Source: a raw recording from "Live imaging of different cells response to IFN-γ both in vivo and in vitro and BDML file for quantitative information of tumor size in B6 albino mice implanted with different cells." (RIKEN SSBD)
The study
Mouse tumour lines carry an interferon sensing probe. Here IFN-gamma-responsive GAS elements drive an mCherry-Akaluc fusion, and constitutive PGK drives nuclear Turquoise-GL as a reference. Only Akaluc luminescence is imaged here.

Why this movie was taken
It is one session from a cohort imaged repeatedly on successive days, so its movies are not independent replicates. Anaesthetised B6 albino mice lie in two rows, 3 days after subcutaneous implantation of BrafV600E melanoma cells. The layout is unrecorded for this day; inferred from other days, upper row parental (left) and Gnaq-/- (right), lower row Ifngr1-/- (left) and Gnaq-/- Ifngr1-/- (right), probably three positions each. Knockouts are in the implanted cells, not the hosts. Left panel: lit reference image. Right: luminescence, black-red-yellow-white, square-root scale, baseline-subtracted, lightly smoothed, fixed contrast. Frames are 30 s apart, 0 to 55.0 min; frames 11-20 are black filler for a pause (4.5 to 9.9 min). AkaLumine-HCl was injected intraperitoneally at about 5 min, inferred to be during the pause; each mouse's exact time is unknown. Light depends on substrate supply, tumour size and depth as well as reporter level. Nominally 500 µm per pixel, unverified.

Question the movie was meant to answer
Where is luminescence detected, how does it change over the session, and does it differ between positions?

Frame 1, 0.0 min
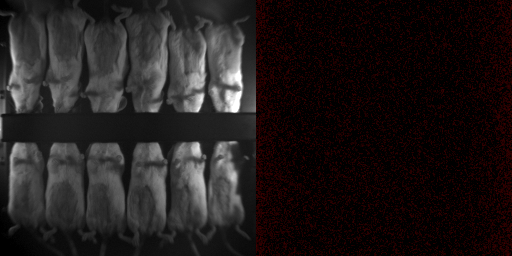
The system is an implanted tumour under the skin of a living mouse, where host immune cells and melanoma cells exchange signals. From other work, activated T and NK cells release IFN-γ, which binds the tumour cell's IFNGR1/IFNGR2 receptor. JAK1/JAK2 then phosphorylate STAT1, and its dimers bind GAS elements, here driving mCherry-Akaluc. Akaluc makes light only when oxidising AkaLumine, using ATP and oxygen, so injected substrate must pass from the peritoneum into blood and then tumour.

Ifngr1-/- tumour cells cannot sense IFN-γ even if the intact host makes it, so they should reveal IFN-γ-independent reporter expression. Gnaq-/- cells lack Gαq; this probably tests whether Gq signalling in the tumour shapes the immune attack that produces IFN-γ. Day 3 is early, when NK cells would be likelier IFN-γ sources than newly primed tumour-specific T cells.

Twelve anaesthetised mice lie six per row, heads toward the central bar, and no tumour can be made out in the lit view. The luminescence panel holds only scattered background noise, with no focus matching any animal. This fits Akaluc without substrate and shows no detectable carry-over from any earlier dose. The darkness cannot yet tell us whether the tumours have sensed IFN-γ.

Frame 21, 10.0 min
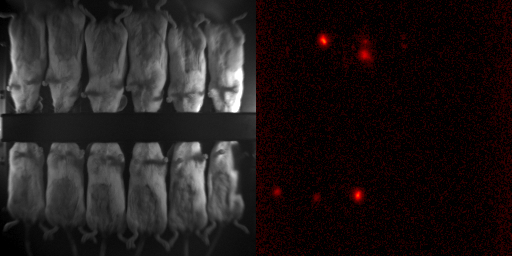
AkaLumine has probably begun reaching Akaluc in several implants, after handling that left some animals slightly repositioned across the pause. The mice were dark through 3.5 min; by 10.0 min compact foci glow in the mid-to-rear trunk of the second and third upper mice and the first three lower mice, with a barely visible trace in the fourth upper mouse. A few minutes is too short for a new IFN-γ-to-STAT1 response to build this much protein, so substrate is probably revealing Akaluc already present.

If the inferred layout holds, the lower foci are Ifngr1-/- tumours. Their light cannot come from their own IFN-γ sensing; leaky GAS-reporter expression, or STAT1 activation by another cytokine such as type I interferon, could explain it. The third upper mouse's diffuse, uneven glow may mix tumour light with scatter or substrate background.

Light is concentrated in the left half of both rows. Staggered injection could produce that as readily as Gnaq genotype, so dark positions are not yet negative.

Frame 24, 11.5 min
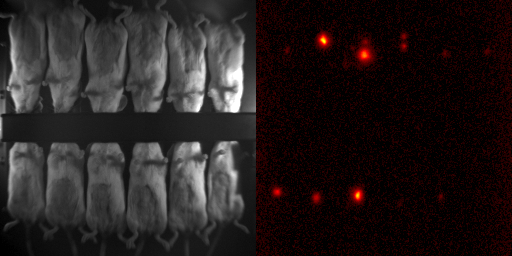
AkaLumine is entering all the lit implants quickly, and more of them now hold enough to reveal their Akaluc. Over 1.5 min the second upper and the first and third lower mice brighten two- to threefold, and the third upper and second lower mice three- to almost fivefold; the third upper resolves into a strong focus with a weaker one nearer the tail. Proportional rises this fast, shared across inferred genotypes, fit substrate delivery much better than new IFN-γ-driven synthesis.

The fourth upper mouse's trace strengthens into two foci along the body, possibly a split implant. Weak foci emerge in the first upper mouse by 10.5 min, then in the fifth and sixth upper and fifth lower mice by about 11 min; the fourth lower is at the noise limit and the sixth remains dark.

Delayed appearance on the inferred Gnaq-/- side fits later injection, but low reporter or few cells would also delay detection. The first upper mouse's dimness shows that position or inferred genotype alone does not set brightness.

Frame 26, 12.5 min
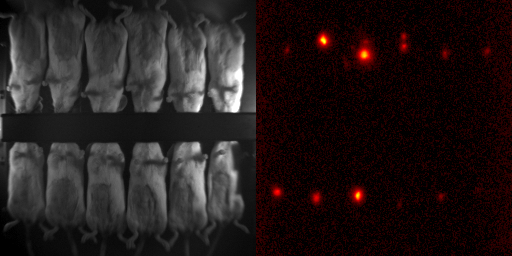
Every implant is still filling with AkaLumine, but those that lit early are now rising by a smaller proportion per minute than those that lit late. Over this minute the fourth, fifth and sixth upper mice and the fifth lower mouse gain roughly two- to more than threefold, and the first upper about doubles. The third upper gains about half again, the first and second lower about 40 and 70%, and the second upper and third lower only 10-20%. The square-root scale makes the gains in the bright cores look smaller than they are.

This difference helps separate delivery from reporter level. With substrate below saturation, an implant with less Akaluc should be dimmer but rise by the same proportion on the same supply curve. Unequal proportional rises therefore suggest that the inferred Gnaq-/- side, and also the first upper mouse, are at an earlier point of uptake, through later injection or slower delivery to the tumour.

The fourth lower mouse now shows a faint focus just above noise, and the sixth a first trace in the last frame. Comparing inferred genotypes still requires each implant's plateau.

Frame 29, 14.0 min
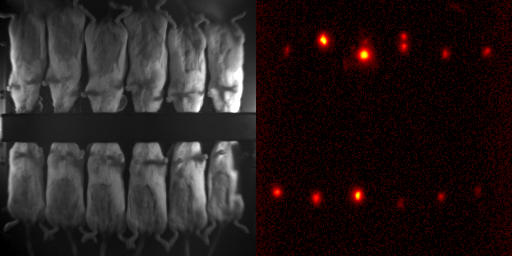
AkaLumine has now reached Akaluc-bearing cells in every animal. The sixth lower mouse, at most a trace before, holds a weak mid-trunk focus that strengthens from 13.0 to 14.0 min, so its earlier darkness was not proof of an absent implant or silent reporter.

Supply is still rising everywhere. The fifth and sixth upper and the fourth to sixth lower implants gain two- to over threefold in 1.5 min, the fourth upper and first upper about double, the first and second lower gain about half to two thirds, the third upper about 40% and the second upper and third lower about a fifth. The dimmest implants therefore have the steepest proportional rise, which continues to fit later or slower substrate arrival rather than simply less reporter.

If the layout holds, all six Ifngr1-/- implants now emit, so detectable light alone does not report IFN-γ sensing; the signal above this receptor-independent level would be the informative part. The inferred double knockouts are dimmest as a group, but the first upper mouse remains far dimmer than its presumed parental neighbours. Implant size, depth or local perfusion could therefore account for as much variation as genotype.

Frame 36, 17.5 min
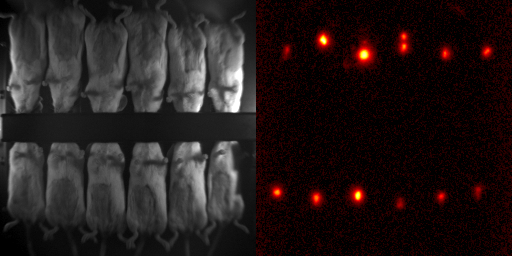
AkaLumine supply is rising in every implant, and none has yet reached a balance between delivery and loss. Over 3.5 min the sixth lower mouse gains most, about fourfold, its faint trace becoming a clear focus elongated along the body. The fifth and sixth upper and fourth lower implants about triple, the first and fourth upper more than double, and the first and second lower nearly double. Even the most advanced implants, the second and third upper and third lower, gain about a third to a half. The first upper mouse's slow filling shows that a late course is not confined to the inferred Gnaq-/- side.

The third upper mouse's weaker tail-side focus behaves differently: it stops rising at about 15.5 min and ends near its starting level while the main focus brightens by almost half. Light scattered from the main focus should have grown with it, so this light has its own source, perhaps a small separate deposit with a briefer substrate supply, or non-specific AkaLumine light, which other work has seen from liver after intraperitoneal dosing (PMC8803776).

The inferred double knockouts remain dimmest as a group, but their unfinished rise still prevents a genotype comparison.

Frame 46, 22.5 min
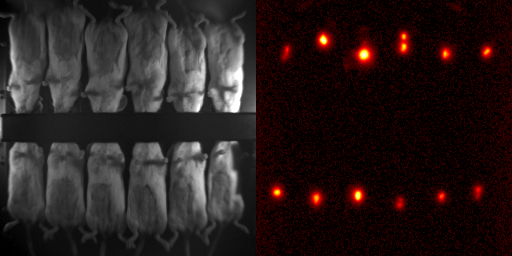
Most implants are still gaining usable AkaLumine strongly, while the two brightest upper ones approach a balance between supply and loss. Over five minutes the first, fifth and sixth upper and the fourth and sixth lower roughly double, the fourth upper and fifth lower gain about 70%, and the first and second lower about half. The third lower adds about a quarter and the second and third upper less than a fifth, nearing their ceiling. Filling time does not follow inferred genotype: the fifth lower is further along than its presumed Ifngr1-/- neighbours, and the first upper is among the slowest.

This late filling narrows the early left-right contrast in the upper row, so much of that contrast was timing rather than reporter level. The inferred double knockouts still trail their Ifngr1-/- neighbours. However, the third lower implant, presumed Ifngr1-/-, is several times brighter than the presumed parental first upper one, so brightness still does not sort by IFN-γ receptor status.

The third upper mouse's tail-side focus loses about a third of its light while the main focus still brightens, so the two do not share one supply curve. The general haze grows with the main focus, as scattered tumour light should.

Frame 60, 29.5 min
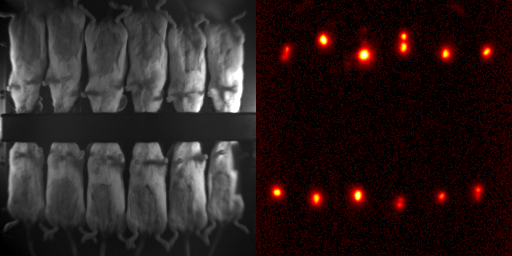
AkaLumine delivery and loss are now close to balance only in the earliest implants: over seven minutes the second and third upper hold steady and the third lower gains about a tenth. The fifth lower gains about 20% and levels off. The others are still filling, the first and fifth upper and the fourth and sixth lower by about 60%, the sixth upper by 40%, and the fourth upper and first and second lower by about 30%. In the first upper implant the head-side part doubles while the rear part gains half. Both share one injection, so local perfusion or access must differ within that implant. The fourth and sixth lower each show two lobes along the body, probably two pockets of implanted cells.

Genotype comparison is therefore only partly fair. The fifth lower implant has levelled off and is still far dimmer than the Ifngr1-/- implants, so delayed arrival does not explain its deficit; lower reporter, fewer cells, greater depth or poorer perfusion remain possible. The presumed parental implants still range from the dimmest in their row to the brightest of all, so these levels do not isolate an IFN-γ-dependent contribution.

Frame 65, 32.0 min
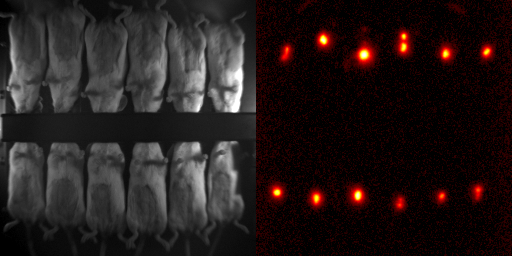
AkaLumine supply and loss are balanced in some implants but not all. The second and third upper and fifth lower hold steady over these 2.5 min, whereas the first upper gains about 15%, the fourth lower 12%, the fifth upper and second and sixth lower around 9%, and the others a few per cent. Where light is steady, the local product of active Akaluc and usable substrate is roughly constant, with ATP and oxygen apparently sufficient to sustain it. It does not show that IFN-γ signalling has stopped, because reporter protein probably changes over hours.

The rank order holds. The third upper implant remains brightest, and the inferred double knockouts still trail the presumed Ifngr1-/- implants. Their fourth and sixth mice have not finished filling, but the levelled fifth is also dim, so timing is unlikely to be the whole deficit. Tumour-cell number, depth and perfusion remain alternatives to lower reporter expression. The faint streaks beyond the upper row's hindquarters are probably reflected light, not additional tumour sites.

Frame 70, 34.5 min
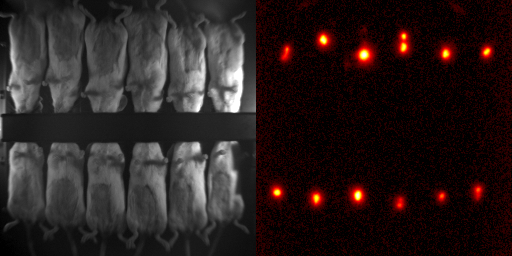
Slow AkaLumine filling continues in the late implants while the early ones are flat or just past their peak. Over these 2.5 min the first upper and fourth lower gain about 10%, the fifth and sixth upper and sixth lower 6-7%, and the fourth upper and third lower a few per cent. The third upper and first and second lower are essentially unchanged. The second upper and the fifth lower are about 5% lower, too little to call washout on its own.

About half an hour after the inferred injection, blood and the peritoneal cavity are probably still supplying several tumours faster than Akaluc consumes substrate and the body clears it, while in others the two are matched. The inferred double knockouts stay well below the presumed Ifngr1-/- implants. Two of them are still gaining and one is not, yet all three are dim, which weakens late filling as the sole explanation but cannot separate lower Akaluc from fewer cells, greater depth or poorer perfusion. The unimaged constitutive reference would help with cell number.

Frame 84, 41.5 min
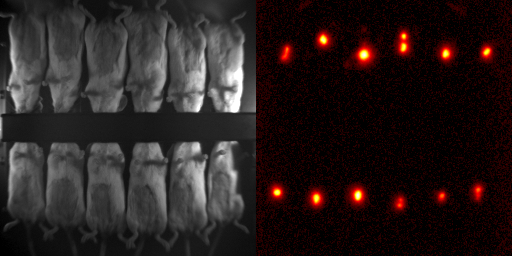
The twelve implants now follow different courses over seven minutes. The first upper, fourth lower and second lower still gain about 15%, and the fifth and sixth upper and sixth lower about 11%; the first and third lower gain a few per cent, and the fourth upper and fifth lower are flat. The third upper, brightest of all, has begun a slow fall of about 7%, probably because its substrate is now cleared or consumed faster than it arrives. The first upper implant gains mainly in its head-side part, about a third against 6% for the rear part, so uptake remains uneven inside it.

Where light is flat, a second reading is possible besides matched supply and loss. From other work, Akaluc in cells saturates at roughly 20 µM AkaLumine in culture (PMC8803776), so enzyme near saturation could hold its light steady even while substrate slowly falls. This movie cannot show whether saturation was reached, and implants whose light still changes are less likely to be there.

The inferred double knockouts stay dimmer than the presumed Ifngr1-/- implants, while the presumed parental group still spans dim to brightest. Variation between implants remains too large to isolate IFN-γ sensing from tumour-cell number and depth.

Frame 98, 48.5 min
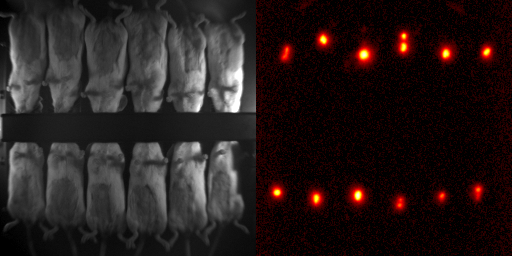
AkaLumine loss now exceeds supply in the implants that filled first, while the late ones are still gaining slightly. Over these seven minutes the second upper falls about 10% and the third upper about 6%, declines that the square-root scale largely hides in such bright cores. The fifth lower drops about 9% and the first lower about 5%. The fifth and sixth upper and sixth lower still rise by around 5% and the fourth lower by 8%; the fourth upper and third lower are flat. In the first upper implant the rear part falls about 10% as the later-filling head-side part holds or rises a little.

The order of fading broadly follows the order of filling, not inferred genotype: it appears in presumed parental and Ifngr1-/- implants and in one double knockout. Falling substrate is the likelier cause than loss of reporter, since Akaluc protein probably turns over more slowly. Reduced perfusion or oxygen under prolonged anaesthesia could also contribute. The double knockouts' deficit was present before any fading, so washout did not create it, and IFN-γ sensing remains unseparated from cell number and depth.

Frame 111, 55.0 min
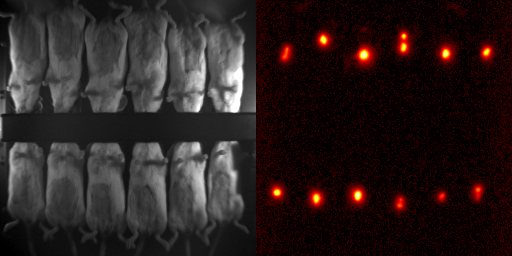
AkaLumine supply and loss end the session at different balances in different implants. The fifth lower keeps fading, by nearly a fifth over these 6.5 min, and the fourth upper and sixth lower ease by about 5%. The second and third upper are at most a little lower. The fifth upper still gains about 5%, and the first upper's head-side part rises while its rear part falls. Slow substrate washout fits the fifth lower best, though falling perfusion or oxygen is not excluded.

Taken together, all twelve implants contain active Akaluc three days after implantation. Nearly all the change in light looks like substrate kinetics: implants reached 90% of their peak anywhere from about 18 to 42 min, roughly 13 to 37 min after the inferred injection, and the earliest then lost 15-20% by the end, the fifth lower nearly 30%. If the layout holds, the Ifngr1-/- implants emit without sensing IFN-γ themselves, so light alone does not report that signal. The double knockouts remain dimmest as a group, with the presumed parental first upper barely brighter. Lower reporter expression in the double knockouts is possible, but resolving it from cell number, depth and perfusion needs the constitutive reference, confirmed positions and independent cohorts.

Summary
Implanted melanoma cells report IFN-γ sensing when STAT1 acts on GAS elements to drive mCherry-Akaluc, but Akaluc emits only once AkaLumine arrives with ATP and oxygen available. All twelve mice were dark from 0 to 4.5 min, before the inferred injection. By 10.0 min, compact foci glowed in five mice, the second and third upper and first three lower. The remaining implants appeared over the next minutes, the sixth lower last, clear by about 13 to 14 min. Filling then differed widely: the second and third upper reached 90% of their peak by about 19 min, the fifth lower by 26 min, the first and third lower and fourth upper by about 30 min, and the first, fifth and sixth upper and the second, fourth and sixth lower only at about 37 to 42 min. The early second and third upper later lost 15-20% and the fifth lower nearly 30%, while the fifth upper was still rising slightly at 55.0 min. This course fits substrate filling pre-existing Akaluc, then slow clearance. New IFN-γ-driven synthesis would probably be too slow to explain the rise.

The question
The movie answers where and when clearly, and the comparison between positions only partly. Every mouse has one main mid-to-rear trunk site, sometimes split into two foci: none at 0.0 min, uneven at 12.5 min, all twelve by 14.0 min, most still rising at 22.5 min, and a mixture of rising and fading after 35 min. Peak light, relative to the third upper (brightest), is about 20-100% in the presumed parental implants, 40-70% in Gnaq-/-, 45-75% in Ifngr1-/- and 13-19% in the double knockouts. The double knockouts are dimmest as a group, but the presumed parental first upper is barely brighter. In the July day-3 session, whose layout is recorded, the double knockouts are again dimmest and the Ifngr1-/- implants about as bright as parental, which supports the inferred layout. With about three mice per group, uncertain injection times and no cell-number reference, these differences still cannot be assigned to Gnaq or IFN-γ sensing.

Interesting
1. Presumed Ifngr1-/- implants emit strongly, the third lower over three times the presumed parental first upper at peak. Leaky expression, or type I interferon activating STAT1, could drive the reporter. The light is certain, the genotype and cause are not. Confirm genotypes, normalise to Turquoise-GL, then block IFNAR1 or mutate the GAS sites.

2. Implants fill and fade on different schedules that do not sort by inferred genotype. Staggered injection probably contributes, but in the first upper implant the head-side part reaches half its peak about 8 min after the rear part and is still rising as the rear part fades. Both share one injection, so local perfusion or access must matter too. I am confident of the delays, not their cause. Log injection times, compare intravenous dosing and image a perfusion dye.

3. Several implants have two foci along the body, clearest in the fourth upper and also in the fourth and sixth lower, where both foci rise together. These may be separate cell deposits or one patchy deposit. The third upper mouse's weak tail-side focus instead peaks near 15.5 min and fades almost completely while the main focus stays bright, so it may be a transient, possibly non-tumour AkaLumine signal; the same position shows none in the day-4 session. Section the implants for nuclear Turquoise-GL, mCherry, vessels, and NK and T cells: matching Turquoise-GL gaps would favour separate deposits.

